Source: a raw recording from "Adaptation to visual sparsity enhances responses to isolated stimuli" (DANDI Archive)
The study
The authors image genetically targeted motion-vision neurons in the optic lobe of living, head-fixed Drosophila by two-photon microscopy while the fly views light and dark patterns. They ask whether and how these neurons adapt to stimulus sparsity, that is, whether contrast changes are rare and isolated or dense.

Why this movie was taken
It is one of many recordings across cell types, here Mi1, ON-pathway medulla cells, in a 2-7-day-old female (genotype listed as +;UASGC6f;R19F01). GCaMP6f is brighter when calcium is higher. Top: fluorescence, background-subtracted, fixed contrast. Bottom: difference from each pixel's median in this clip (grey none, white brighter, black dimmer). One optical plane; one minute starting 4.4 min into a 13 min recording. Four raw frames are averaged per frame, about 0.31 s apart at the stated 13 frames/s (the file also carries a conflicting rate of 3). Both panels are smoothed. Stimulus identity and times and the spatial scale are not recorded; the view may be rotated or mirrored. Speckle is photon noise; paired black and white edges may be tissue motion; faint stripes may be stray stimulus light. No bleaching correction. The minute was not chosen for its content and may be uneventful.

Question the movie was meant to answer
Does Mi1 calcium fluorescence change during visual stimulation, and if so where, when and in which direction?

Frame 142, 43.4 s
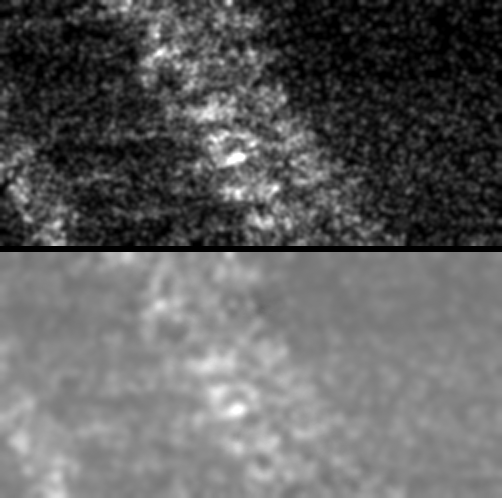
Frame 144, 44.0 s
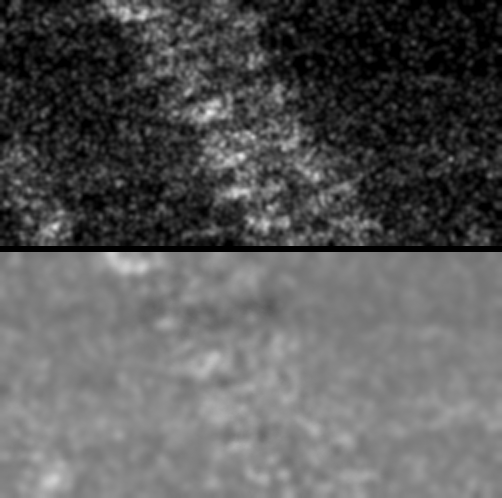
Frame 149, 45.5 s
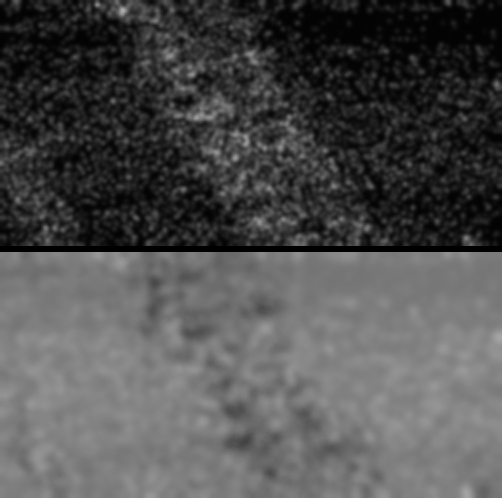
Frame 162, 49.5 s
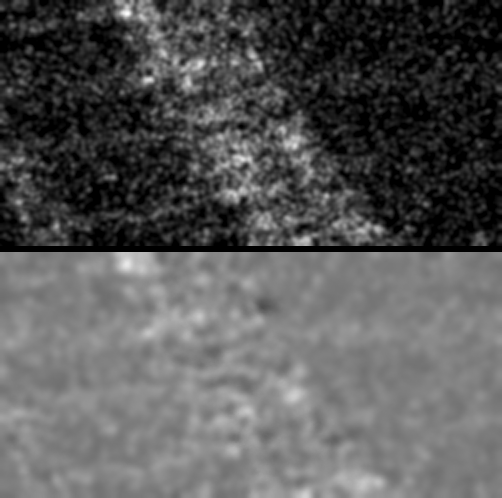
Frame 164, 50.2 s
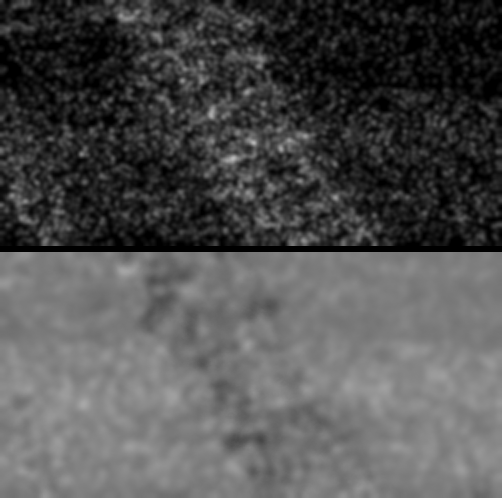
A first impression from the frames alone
Largest calcium rise of the minute follows a roughly 15 s flicker-like, low-calcium interval. Seen: calcium lies mostly below median from 45.2 to 56.9 s while stray light fluctuates from frame to frame. It then climbs from 57.2 s and reaches nearly three times any earlier broad rise (estimate in the notes). The stripe pattern resembles that before 42.5 s, but no earlier event in that regime is comparable. The rise starts at 57.2-57.5 s, before the stripes return at 57.8 s, so the display switch is not its only cause. Inference: dense flicker may lower tonic calcium and leave Mi1, or its inhibitory surround, in a more sensitive state (rebound or gain recovery). This bears directly on adaptation to sparsity. A brighter or larger ON stimulus, or better focus (arbors look crisper), could explain it equally simply.

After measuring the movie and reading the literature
Largest calcium rise follows a flicker-like dim interval
In one fly, visual neurons called Mi1 dimmed modestly while light leaking from the display fluctuated for about 15 seconds, then brightened about 2.5-fold as the display changed back; this happened once, and nothing shows that the dim period caused or enlarged the brightening.

The tests that would support a rebound could not be run: no stimulus log, no matched step before flicker, and no second transition. What follows is one rise in one fly.

Mi1 cells are ON-pathway neurons that report brightening. Fluorescence of the Mi1 strip averages 63 before 42 s, 49 from 45 to 57 s, and peaks at 157 at 58.8 s. The peak is 2.9 times the next largest rise and involves the whole strip and its neurites. Stray light independently marks the display: fine stripes vanish at 42.8 s and return at 57.8 s. The first reader's description is right.

Artefacts do not explain the rise. It survives row-matched background subtraction, the column pattern is preserved after registration, and a noise-unbiased sharpness measure that detects deliberate blur shows no change. A tissue step of one to two raw pixels near 44 s may add to the dimming. Four-frame averaging could alias the flicker and blur onset order by about 0.3 s, but would not create the rise.

The claim that calcium rose before the display switched is marginal. Frames 187, 188 and 189 are equalled or exceeded by 3, 0 and 2 of 39 interval frames; only frame 190, after the stripes return, exceeds all 136 frames before the interval.

A preceding flicker interval is also not needed for a response this large. In another Mi1 fly, the first appearance of stripes brought a roughly four-fold jump within two frames, with no such interval visible in the 4 s before. In a third, stripe onset accompanied a smaller rise on top of an ongoing event. Two Tm2 flies, OFF cells, showed no rise at a weak stripe step. Ten events in one Mi1 fly reach 2.3-3.4 times the 10th percentile, against 3.4 here. Large strip-wide events also occur in the third fly before clear stripes, so a spontaneous event remains possible.

Some measurements go against my reading. Similar stripes for the first 42 s evoked nothing comparable, so the stimulus content must have changed, not just the stripes. The rise at entry into the interval began in the middle columns about 0.6 s before the stripes fell, so it is not clean support.

Seen: dimming, display change, large rise. Untested: what drives it, and whether flicker enlarged it. The nearest opened paper, a review, already states that Mi1 rescales its responses to contrast, and the dataset abstract reports sparsity-dependent responses; the source paper itself could not be read. I put an ordinary stimulus response at about 65%, a spontaneous event at 16% and post-flicker rebound at about 10%.

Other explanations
1. Spontaneous or state-dependent strip-wide event coinciding with the display change (about 16%). For: movie 702 shows four events (8.6, 22.2, 28.3, 37.5 s) of 12.6-17.2 times the 10th percentile before clear stripes (about 11) appear at 39.7 s, with cell bodies involved (strip/soma r = 0.91). Against: stripe signal there rises slightly with calcium (1.9 to 3.2), so some leakage or a dim stimulus is not excluded; no behaviour record; the timing here fits the display.

2. Rebound or gain recovery after dense flicker (about 10%). For: the lowest values (31-39) come just before, then an overshoot. Against: 1 transition; no matched step; similar or larger fold-changes without such an interval in movie 861; the second largest rise of the clip is at entry into the interval.

3. Dark-to-light step at the interval's end (a form of the main explanation). For: minimum at 56.3-56.9 s. Against: background noise, the only luminance proxy, is not clearly low then.

4. Motion or focus (about 5%). For: the 43-44 s tissue step may add to the dimming; frames 190-192 register 1-1.5 raw px sideways, which a changed signal pattern can also give. Against: preserved pattern, no sharpness change with a working blur control.

5. Stray light or detector gain (under 3%). Row-matched subtraction leaves the rise.

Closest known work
PMC10213501 (passages opened): nearest opened paper. Review stating that Mi1 can rapidly rescale response amplitude to the range of stimulus contrasts (citing Drews 2020, Matulis 2020), that Mi1 is ON-selective and responds well to full-field light, and that octopamine changes medulla filters. Same: contrast-dependent gain in Mi1. Left over as new: only a possible overshoot after flicker, seen once and not attributable.

Dataset abstract (record, opened). Same data and question; no transition rebound stated.

PMC7003801 (Matulis 2020). Attempted, not in the open collection; probably closest, not verified.

PMC11450186 (passages opened). Luminance gain control in Tm cells of the OFF pathway. Other cells, luminance not sparsity.

PMC8967382 (abstract only). First-order interneurons carry contrast and luminance to the ON pathway. Not Mi1 after flicker.

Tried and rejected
- Stray light as cause: row-matched subtraction leaves the rise.
- Sharper focus: first measure confounded by brightness (a check's code failed, the numbers are); replaced by a noise-unbiased one with a blur control, no change.
- Tissue shift as full cause of dimming: interval mean 48.3 after moving the ROI.
- Entry into the interval as a mirror-image display response: weakened, because the middle region rises from 42.2 s (68 to 88, then 112) while stripes fall only at 42.8 s.
- Background noise as a luminance readout: correlates with Mi1 one frame later (r = 0.54; 39 frames, five lags tried), but clipping and background subtraction make it weak.
- Replication of the transition: none in five movies.
- Processing: four-frame averaging can alias fast flicker into the apparent slow banding, so 'flicker-like' is a label, not a measured frequency, and could blur onset order by about 0.3 s, the same size as the claimed early onset. The per-frame background subtraction removes mean luminance, and a bright background could change the subtracted offset; row-matched subtraction covers this for the rise. The one-minute excerpt hides earlier transitions and truncates the response. None of these would make a 2.5-fold rise with column structure.

